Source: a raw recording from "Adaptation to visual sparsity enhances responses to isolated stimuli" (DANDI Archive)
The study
The authors image genetically targeted neurons of the motion-vision pathways in the optic lobe of living, head-fixed Drosophila viewing light and dark patterns. They ask how these neurons adapt to stimulus sparsity, that is, whether contrast changes are rare and isolated or dense. The optic lobe is built of repeating columns serving neighbouring points of the visual field.

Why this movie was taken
It is one recording of many across cell types, not chosen for what it shows, and may be uneventful. L5 lamina neurons (ON pathway) of a 2-7-day-old female express GCaMP6f (UAS-GC6f; R21A05-AD, R31H09-DBD), brighter when calcium rises. One optical plane, 930 nm excitation. Top: fluorescence. Bottom: change from each pixel's median in this clip (grey none, white brighter, black dimmer). First minute of a 15 min recording, 0 to 59.69 s, 195 frames, each averaging 4 raw frames at a stated 13 frames/s (the file also carries a conflicting rate of 3). Background subtracted, smoothed, fixed contrast. Stimuli and their times are not recorded; scale unknown; orientation may be rotated or mirrored. Speckle is photon noise, paired black and white edges may be tissue motion, and faint stripes stray stimulus light; motion and bleaching were not further corrected.

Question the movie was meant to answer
Does the calcium signal of L5 neurons change during visual stimulation, and if so when, where and in which direction?

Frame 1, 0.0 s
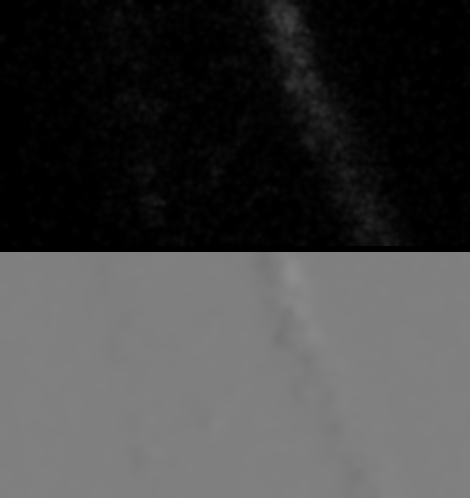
L5 is one of five lamina monopolar cell types, with one cell per column. Each sends an axon into the medulla, where it is known to arborize in layers M1/M2 and again in M5. Neighbouring columns line up, so the terminals form layered sheets that map visual space. Photoreceptors hyperpolarize L1 with light. L1 releases glutamate, which is inhibitory on many of its targets, so light probably relieves inhibition of L5 and raises its calcium. GCaMP6f reports that calcium, and the experiment asks how it follows light and dark contrast, sparse or dense. A local stimulus should engage a few columns, whereas a wide one should engage the whole sheet.

Here the L5 processes form one continuous oblique band, probably a medulla terminal layer, with a much fainter, patchy band roughly alongside that may be the other layer. I cannot assign either with confidence, and individual columns do not resolve. GCaMP6f is dim throughout, consistent with low calcium, though expression and focus also set brightness. Against the clip median, the main band is lighter on one flank and darker on the other, which fits a slight sideways tissue displacement better than activity. No column-confined response stands out, and whether a stimulus is on is unknown.

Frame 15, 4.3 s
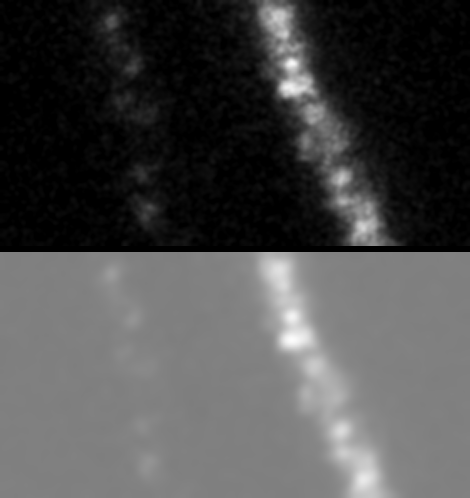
L5 terminals all along the main layer have raised their calcium together. Before that, only one end of the layer was active: its GCaMP6f roughly doubled or more at 0.3 to 0.6 s, fading toward the other end and nearly gone by about 1.5 s, a brief local response of a few columns. The sheet then stayed low through 3.7 s, began to rise everywhere at 4.0 s and brightened strongly by 4.3 s. The half-rise falls at nearly the same moment along the whole band, so the spread is well under 0.1 s. Engaging so many columns at once points to a shared drive, probably a widespread light increment that hyperpolarizes L1 and releases L5 from glutamatergic inhibition. L5 has no direct photoreceptor input [PMC5991427], so the drive must arrive through partners such as L1. Without stimulus times, that link remains a guess.

The rise is uneven. Bright beads now stand out, likely the terminals of single columns or small groups, differing in drive, GCaMP level or focus. The fainter band also brightens as separate beads, which supports it being a second arbor layer of the same cells. Its smaller rise may reflect less labelled membrane or poorer focus rather than weaker calcium.

Tissue motion fits poorly, because both bands brighten several-fold nearly in place. Stray light would not follow the arbors and leave the neuropil between them almost dark.

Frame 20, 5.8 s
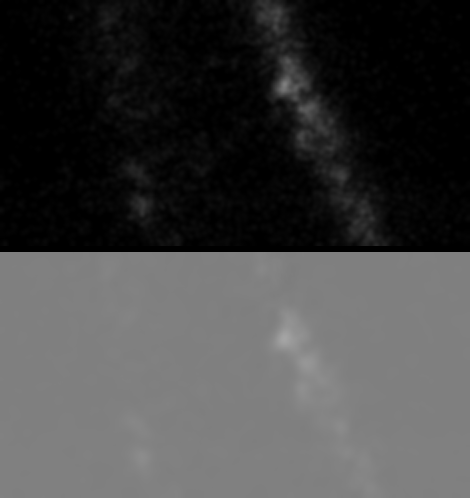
The L5 terminals are clearing the calcium they gained together, so this was a transient rather than a lasting shift. GCaMP6f stayed near its peak through 4.6 s, fell fastest between then and 5.2 s, and is now close to the clip median along much of both layers. Calcium extrusion and GCaMP6f's own off-kinetics, usually a few hundred milliseconds, probably set much of this slope. The drive therefore probably weakened soon after 4.6 s, either because the light ended or dimmed, or because the response adapted to maintained light; without stimulus times I cannot separate these.

Recovery is uneven, and not only because clearance differs. Two beads at one end of the fainter layer brighten a second time at 5.5 s, while the beads at the other end do not. The central cluster of the main layer meanwhile halts its fall, holding about a third of its peak while the terminals on either side keep dimming. A small second input to a few columns would explain both, since slow clearance alone cannot raise a signal. The tissue also shifts slightly sideways here, which could alter the apparent sizes but hardly reverse the trend in one pair of beads.

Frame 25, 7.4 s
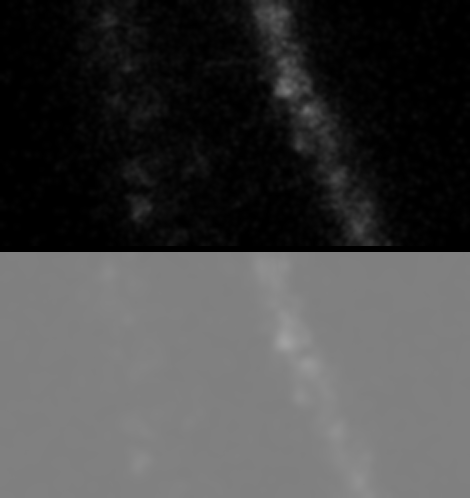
The L5 terminals have fired off a second calcium transient before fully clearing the first. GCaMP6f rises along the whole main layer by 6.2 s, peaks near 6.5 s, then falls steadily to slightly above the clip median by 7.4 s. The second layer follows the same course more weakly, and again no spread along either layer is visible. Because both layers are shared by the same cells, this probably reflects one drive reaching many columns at once.

A rise about 2 s after the first suggests a repeated wide-field stimulus, perhaps light increments separated by dimming. Adaptation to one maintained light could end a transient but would not readily start another. Two events do not yet establish a rhythm.

The central cluster in the main layer and the bead at one end of the fainter layer again stay raised longest. That repetition favours stable local differences in input, calcium handling or labelling over a chance focus shift, though brighter labelling alone could leave a larger residual signal.

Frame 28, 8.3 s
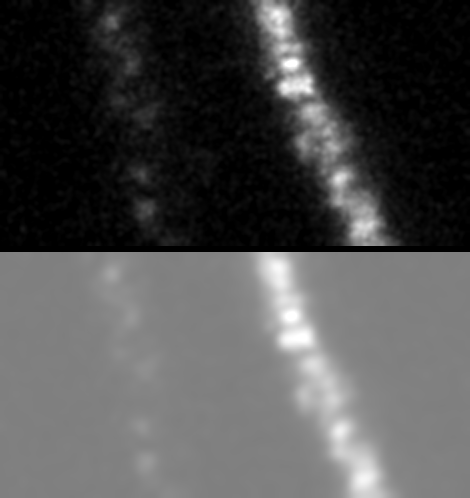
The L5 terminals are launching a third calcium transient, again across the whole main layer. GCaMP6f decayed almost to the clip median by 7.7 s, rose slightly at 8.0 s, mostly near one end, and then jumped strongly everywhere by 8.3 s. That small early rise is real, because the signal at that end about doubled while the central cluster hardly changed. It occupies a single time point, however, so the lead it implies is under about 0.1 s. Columns seeing the change slightly earlier could produce it, but so could line-by-line scanning of the image. The fainter layer brightens in step, as separate beads.

Onsets now fall about 2 s apart twice running, if the stated frame rate is right, which strengthens the case for a repeating wide-field stimulus, probably light increments alternating with dimming. A rhythm shared by the circuit itself remains possible without stimulus times. The jump takes about 0.3 s while the previous decay took about 1 s, as expected if calcium entry is quick and clearance plus GCaMP6f unbinding is slower.

The cluster that recovered last before is again among the brightest, favouring stable local differences in labelling or drive.

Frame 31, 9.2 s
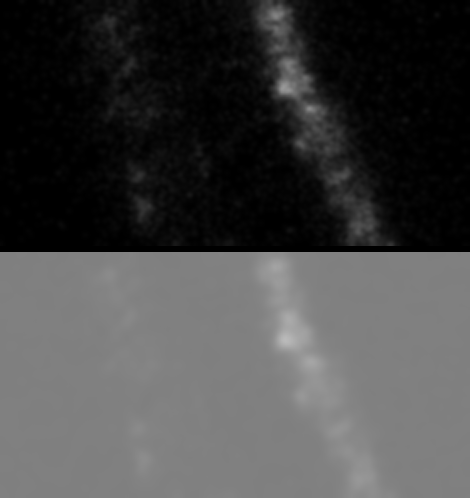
The L5 terminals are now clearing their third calcium transient, with a time course much like the first two. GCaMP6f dips only modestly by 8.6 s, falls more steeply by 8.9 s, and by 9.2 s remains slightly to moderately above the clip median along the main layer. The fainter layer falls in step. The lack of a sustained plateau suggests that the drive is brief, or that L5's response to maintained light is itself transient. The slope still mixes calcium clearance with sensor off-kinetics. The response is not fading over three repeats: the sampled peak along the main layer is, if anything, about a fifth higher than the first.

The central cluster again stays raised longest. Within it, one bead dims faster than its equally bright neighbour, which keeps nearly half of its rise at 9.2 s when terminals at one end keep about a fifth. This lag remains when each terminal is scaled to its own peak, so uneven labelling alone explains it poorly; calcium handling or input may differ between neighbouring terminals.

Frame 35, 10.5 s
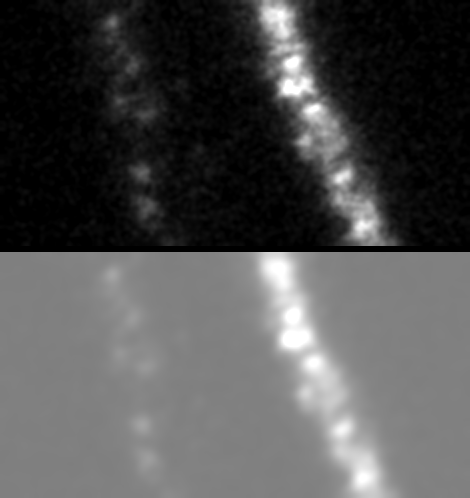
The L5 terminals are launching a fourth calcium transient from a nearly recovered state. GCaMP6f falls close to the clip median by 9.5 to 9.8 s, reaches an intermediate level along the whole main layer at 10.2 s, and brightens strongly by 10.5 s, with the beads of the fainter layer rising in step. Three successive onset intervals of about 2 s now make a periodic drive likely, most plausibly repeated wide-field light increments, though the stimulus remains unseen.

This rise was caught partway. Both ends and the middle are already raised, but the end that moved first at 8.0 s is again furthest along, at over half of its coming rise against roughly a third at the opposite end. The implied lead is under about 0.1 s, so the drive is still essentially shared across columns, and line-by-line imaging could produce so small an offset. The intermediate level may reflect an onset within the averaging window or continuing calcium entry and sensor binding.

The central cluster again clears last. The tissue has shifted sideways at 9.8 s, but the cluster's residual stays the largest when that shift is allowed for.

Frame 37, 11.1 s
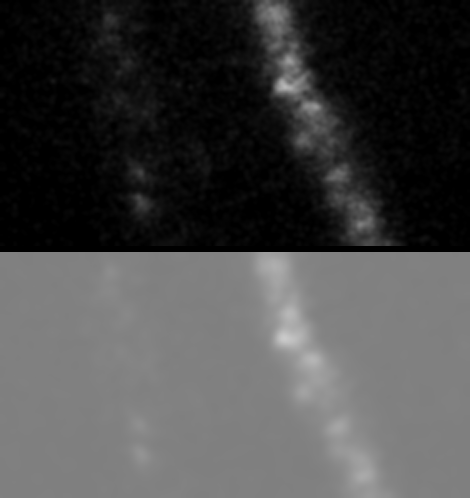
The L5 terminals are already clearing their fourth calcium transient, so 10.5 s was the brightest sampled point and the high-calcium phase lasted well under a second. GCaMP6f drops clearly along the whole main layer by 10.8 s and again by 11.1 s, though it is still moderately above the clip median. Measured from onset, this matches the earlier decays, and no obvious loss of response appears over four repeats. Calcium falling this far between events would let L5 signal each one separately, if these are successive light increments.

The same unevenness returns. In the central cluster, one bead dims ahead of its larger neighbour. In the fainter layer, the beads at one end nearly vanish while the pair at the other end persists. Both layers shift slightly together, so focus may contribute, but recurrence over several cycles favours stable differences in labelling, input or calcium clearance between terminals.

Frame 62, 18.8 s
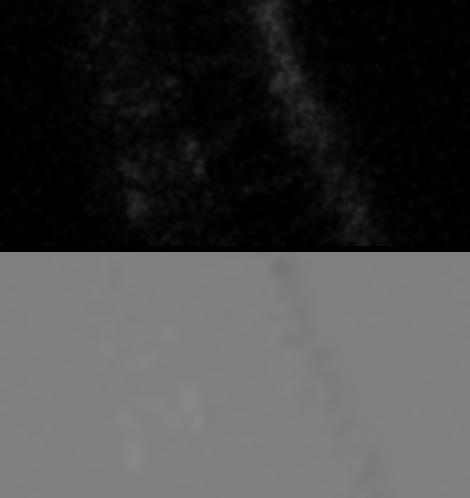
The L5 terminals kept up their rhythm for three more calcium transients and then stopped. GCaMP6f rises along the whole main layer at 12.3, 14.5 and 16.3 s and peaks near 12.6, 14.5 and 16.6 s, making seven events about 2.0 s apart, with no fading from the first to the seventh. The seventh clears by about 18 s, and no eighth follows near 18.3 s. By 18.8 s the main layer is at or slightly below the clip median, so the periodic drive has probably ended, paused or changed contrast.

The central cluster's slow recovery is less stable than it seemed: it clears in step with its neighbours after the fifth and seventh transients. That favours differences in input from one event to the next over a fixed property of those terminals.

The fainter layer does not reset as fully. Its beads at one end, and faint patches between the layers, rise in baseline during the train and remain raised at 18.8 s while the main layer is at rest. A slow residue of calcium in these arbors is possible. The tissue has also moved sideways, and a small change in depth could bring other processes into the plane.

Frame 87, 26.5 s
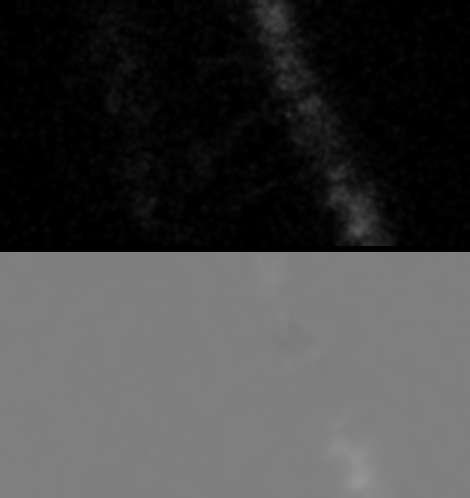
The L5 terminals stayed quiet for several seconds and then raised calcium weakly, first at one end of the sheet. From 18.8 to 24.9 s the main layer sits slightly below the clip median without a single transient, so the wide-field drive had stopped or changed.

At 25.2 s one end of the main layer begins to rise. It is clearly up by 25.5 s, when the opposite end starts to follow, and that far end peaks at 25.8 s. Both ends reach about a fifth to a quarter of a strong response, and the middle gains much less. By 26.5 s the rise is fading, with the later end now the brighter. The order suggests a weak stimulus that reached one side of the visual field before the other, perhaps a patterned or moving one, with a gap where columns responded little. Sideways motion fits poorly, because equal shifts during the quiet period leave the brightness unchanged, although a change in depth is harder to exclude. The fainter layer barely follows.

The patches between the layers and the raised beads of the fainter layer fade over several seconds, to near rest by about 23 s. That is much slower than the transients, so it may be slow clearance, a gradual change of focus, or both.

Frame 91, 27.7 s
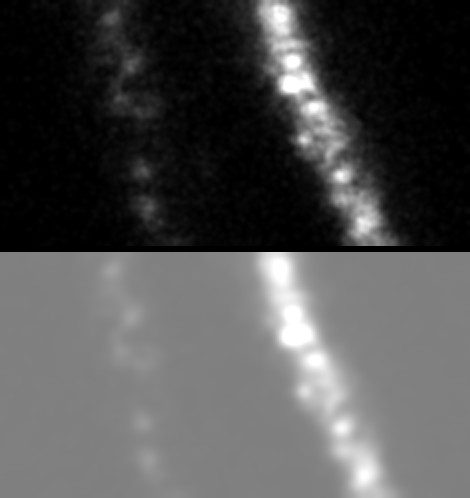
The L5 terminals now respond in sequence. The fainter layer raises its calcium first, starting at one end at 26.8 to 27.1 s while most of the main layer stays low. By 27.4 s its far-end beads have joined, and the main layer is bright at the same end with a gradient toward the other. By 27.7 s the whole main layer is bright, while the fainter one is already dimming. Each layer is crossed in about 0.3 s.

Earlier sheet-wide transients showed no such order, so slow conduction or a fixed lag between arbors explains this poorly. A light edge sweeping the visual field would probably recruit columns in turn. The fainter layer could then lead if this oblique plane cuts its arbors in columns reached earlier. A different cell population there remains possible.

The weak rise of 25 to 26 s had faded but not fully cleared when the wave began. It also started at the end where the wave now starts, so both may belong to one moving stimulus whose first part drives L5 only weakly.

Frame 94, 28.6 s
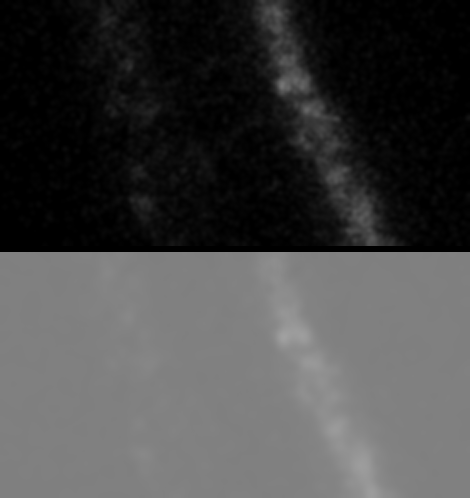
The L5 terminals are clearing calcium along the whole main layer, and the recovery keeps the order in which they were recruited. The end where GCaMP6f rose first loses nearly half of its excess between 27.7 and 28.0 s. The opposite end, the last recruited, hardly dims in that step and is then the brighter of the two. By 28.3 s both are falling, and by 28.6 s only a modest excess remains.

A delayed fall where the rise was also late fits a light edge or patch reaching columns in turn, each giving a brief response, though slower local calcium clearance could look similar. No terminal holds a plateau, so L5 probably signals the change rather than a lasting light level, unless the light was itself brief.

The central cluster does not lag here. Scaled to its own peak, it clears between the two ends, as its place in the sequence predicts. That makes intrinsically slow calcium clearance in those terminals less likely as the reason for their earlier persistence. The fainter layer, which led, is nearly back at the median, with weak beads at one end.

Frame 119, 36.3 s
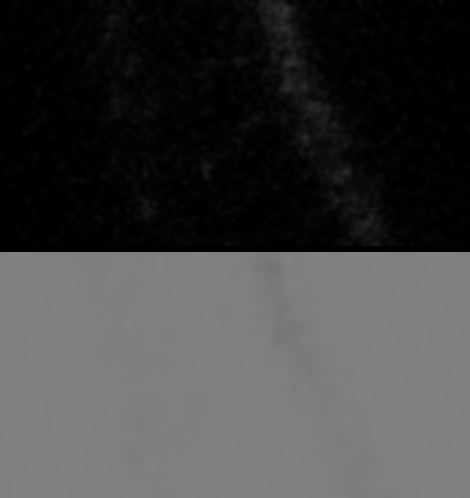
The L5 terminals have returned to a low-calcium state and held it for about 7 s. GCaMP6f falls to slightly below the clip median along the main layer by 29.8 s and stays there through 36.3 s, with the fainter layer similarly dim. No time point in this interval shows a response, including those where the earlier 2 s rhythm would have peaked, near 30.8, 32.9 and 34.9 s. That rhythm has not resumed.

The sequential response near 27 s therefore looks like an isolated event between two quiet periods, as a sparse stimulus might produce. The lack of sustained calcium fits unchanging or absent light, though unseen contrast that L5 ignores is equally possible.

The slight deficit need not mean active inhibition: the median includes time spent responding, and darkening mainly along one flank suggests tissue displacement. The thin process between the layers reappears while calcium is low, so focus, rather than activity, probably reveals it.

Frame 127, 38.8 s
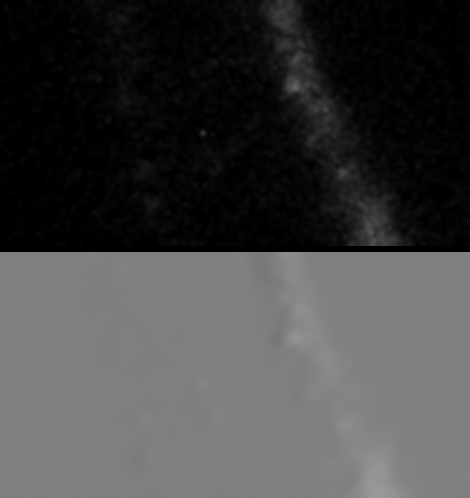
The L5 terminals leave their quiet state with a weaker, slower calcium rise than the earlier transients. GCaMP6f is low along the main layer through 37.2 s, lifts slightly by 37.5 s, is clearly up by 37.8 s and peaks near 38.2 s at roughly a fifth of a strong response. It remains raised at 38.5 s, and by 38.8 s the central cluster is dimming while terminals at one end stay raised. The shape differs from the earlier brisk transients, so the drive was probably a lower-contrast, slower or less favourable light change. Nearly the whole layer rises together, unlike at 27 s.

The fainter layer barely follows, its beads at one end gaining only a little. If both layers belong to the same columns, a weak wide-field response should raise both, and a rise this small would be hard to see there. The band moves sideways during the event, but it shifts almost as far in quiet periods without brightening, and it keeps its width while its signal rises two- to fourfold. I would therefore call this a real, weak response, to which a small change of depth may still contribute.

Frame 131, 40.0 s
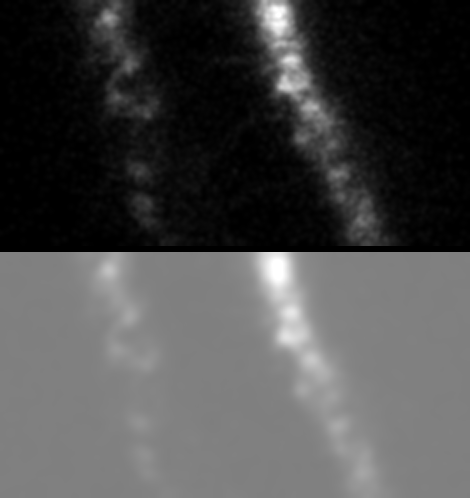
The L5 terminals now pass a calcium rise along the main layer, and it runs opposite to the wave at 27 s. GCaMP6f jumps first at the end recruited last in that earlier wave, by 39.1 s. It reaches the middle and central cluster by 39.4 s and peaks at the far end at 39.7 s, when the first end is already dimming. At 40.0 s the signal still grades upward toward the far end. Each column therefore responds briefly and in turn, crossing the visible sheet in about 0.5 s, as a light edge sweeping the visual field would probably cause. Conduction along a fixed path would not reverse.

The fainter layer reverses too. Its beads nearest the leading end appear at 39.4 s, and those at the far end peak only at 40.0 s, after the main layer has peaked everywhere. Here it trails, whereas near 27 s it led. That argues against a fixed lag between arbors and suggests edges moving in opposite directions over columns this oblique plane cuts differently. The lower beads of the fainter layer rise with the middle of the main layer, so its arbors probably extend to columns beyond the main layer's visible end.

The terminals still raised at 38.8 s sit at the leading end, so that signal may partly have been this wave's onset.

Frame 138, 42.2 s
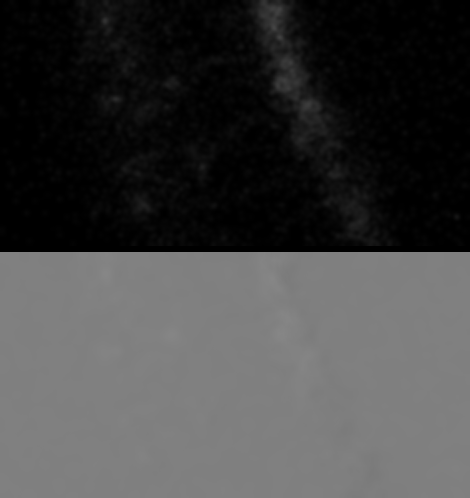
The L5 terminals clear the sweep along the main layer, and then a few of them raise calcium again on their own. GCaMP6f falls along both layers through 40.6 s. At 40.9 s the central cluster and its immediate neighbours have brightened sharply, along with two beads near the leading end of the fainter layer. Toward the leading end the main layer stays low, and at the other end it merely pauses in its decay. Both sites hold to 41.2 s, fade together over about a second and are near the clip median by 42.2 s, as in earlier calcium transients. Motion fits poorly, because only these sites gain clearly and no matching dark edge appears.

This is the clearest local response so far, probably to a light increment covering only a few columns. The two sites also rose together at 39.4 s, and the same beads and cluster stood apart at 5.5 s, when the rest of both layers was dimming. They are therefore probably arbors of the same or nearby columns, cut at offset positions by this oblique plane. That offset would also explain why the fainter layer led at 27 s but trailed at 39 s.

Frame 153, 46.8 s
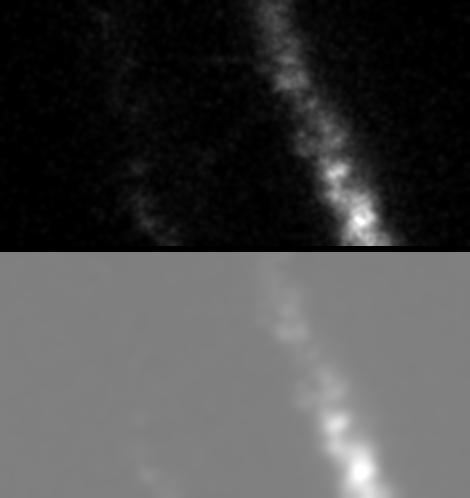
The L5 terminals rest at low calcium for nearly 3 s, then respond in two steps that favour different columns. From 43.1 to 45.8 s GCaMP6f sits at or slightly below the clip median in both layers. At 46.2 s it is moderately raised along much of the main layer, most at one end and in the central cluster, less between them. At 46.5 s that end begins a much stronger rise, and by 46.8 s it and its neighbours are bright while the central cluster has barely changed.

Raised inhibition or sensor gain shared by all columns would scale both sites together, so the second step was probably a separate, more local drive, perhaps a light edge reaching columns at that end. It is the same end at which the 39 s sweep began. Whether the activity goes on to sweep the sheet is not yet visible. Beads at the same end of the fainter layer rise weakly.

A focus change explains the first step poorly, because the thin process between the layers stays visible at 46.2 s and no dark edge appears. This uneven early rise resembles those at 25.5 and 38 s, each of which preceded a sweep.

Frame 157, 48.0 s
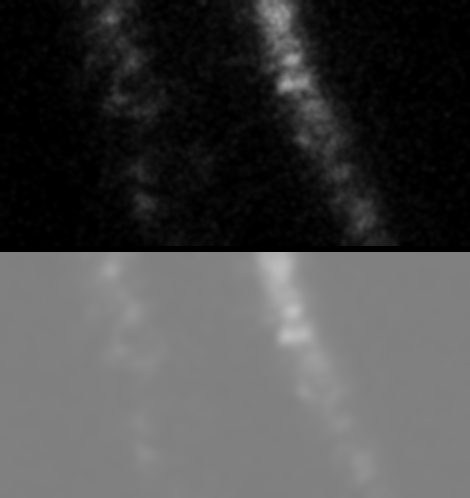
The L5 terminals have carried the response that began at one end across the whole visible sheet, answering the question left open at 46.8 s. GCaMP6f fills the middle and central cluster of the main layer by 47.1 s. By 47.4 s the opposite end is at its brightest while the starting end is already fading. Columns therefore respond briefly and in turn, crossing in about 0.5 s, as a moving light edge would probably cause. By 48.0 s a moderate excess remains, mostly in the late-recruited half.

The fainter layer follows in the same direction, its last beads joining at 47.4 s. In direction and in trailing, this repeats the 39 s sweep and is the reverse of the one at 27 s, so both recent edges probably moved the same way and the first the opposite way.

All three sweeps followed a weaker, uneven rise, but the delay between them varies, from about 2 s at 27 s to roughly half a second here. The early step may thus belong to the stimulus, perhaps a weaker leading part of the same pattern or a background change, rather than to an unrelated local drive.

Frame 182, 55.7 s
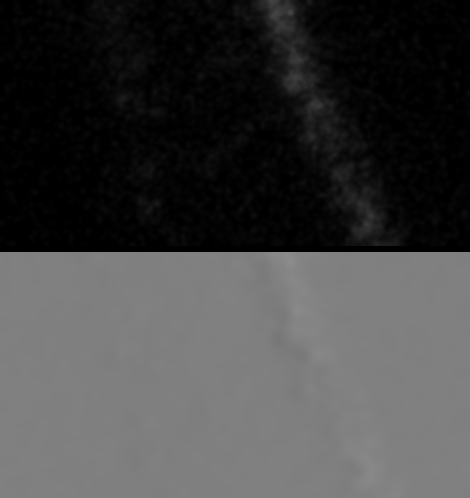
The L5 terminals cleared the sweep, rested at low calcium for about 3 s, then raised it modestly across the main layer. At 49.2 s GCaMP6f keeps only a trace of excess, at the end recruited last. From 50.2 to 53.2 s no time point shows a response, so the effective drive had paused.

The next rise starts at one end of the main layer at 53.5 s, spreads along it by 53.8 s, and reaches its highest level at the opposite end at 54.2 to 54.5 s. It stays at about 15% of a sweep response, and the fainter layer barely follows. It is therefore a weak event of its own, not the tail of a stronger one. It resembles the weak rise at 25 s, which also began at this end, and may be a low-contrast or background light change that reached one side of the visual field slightly earlier.

By 55.7 s about half of the excess remains, so this decay is slower than after the strong transients, perhaps because the weak drive lasts. A dark flank shows that the tissue has moved sideways, but similar shifts at rest leave the total signal unchanged. No sweep is visible yet.

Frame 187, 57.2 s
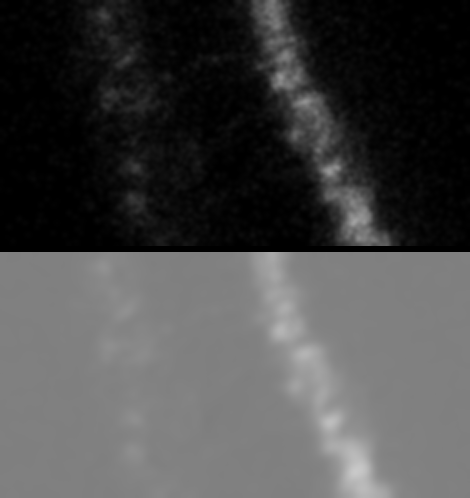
The L5 terminals carry another calcium rise across the sheet and are already clearing it. GCaMP6f lifts first at one end of both layers by 56.0 s. By 56.3 s the main layer is intense there and grades down toward the far end, which peaks at 56.6 s. Recovery keeps that order: by 57.2 s the late-recruited end retains the most excess.

The fainter layer is active along its length by 56.3 s. At 56.6 s its leading beads are dimming while those at the other end peak. This has the direction of the 27 s sweep and is the reverse of those at 39 and 47 s, so two opposite recruitment orders now recur. Light edges moving in opposite directions would probably produce that; a fixed path of conduction or a fixed lag between arbors would not.

The sweep began about 2.5 s after the weak rise at 53.5 s, and at the same end. All four sweeps have now followed such a rise, which may be an earlier phase of the same stimulus, such as a weak leading edge or a background change, though the delay varies widely.

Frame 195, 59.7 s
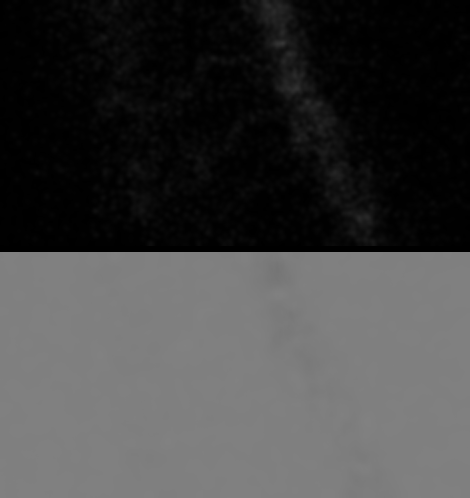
The L5 terminals finish clearing the fourth sweep and end the minute at rest. GCaMP6f falls strongly along the main layer from 57.2 to 57.5 s, is only slightly above the clip median by 58.2 s, and sits at or just below it from 58.8 to 59.7 s. The fainter layer fades with it. The late-recruited end, highest at 57.2 s, loses its lead by 58.2 s, so the order of recruitment leaves no lasting trace. Calcium clearance and sensor unbinding probably set this decay, with no sign of sustained drive.

Light and dark flanks at 58.2 to 58.5 s reflect a sideways tissue shift, so the small final deficit is weak evidence for active inhibition.

Over the minute, L5 calcium clearly rises in brief transients. Seven came together across columns, about 2.0 s apart, from 4.1 to 16.3 s. Later ones were mostly sparse sweeps, two in one direction along the sheet and two in the other. This would suit repeated wide-field light increments followed by edges moving in opposite directions, but without stimulus times that link, and any adaptation to sparsity, remains untested here.

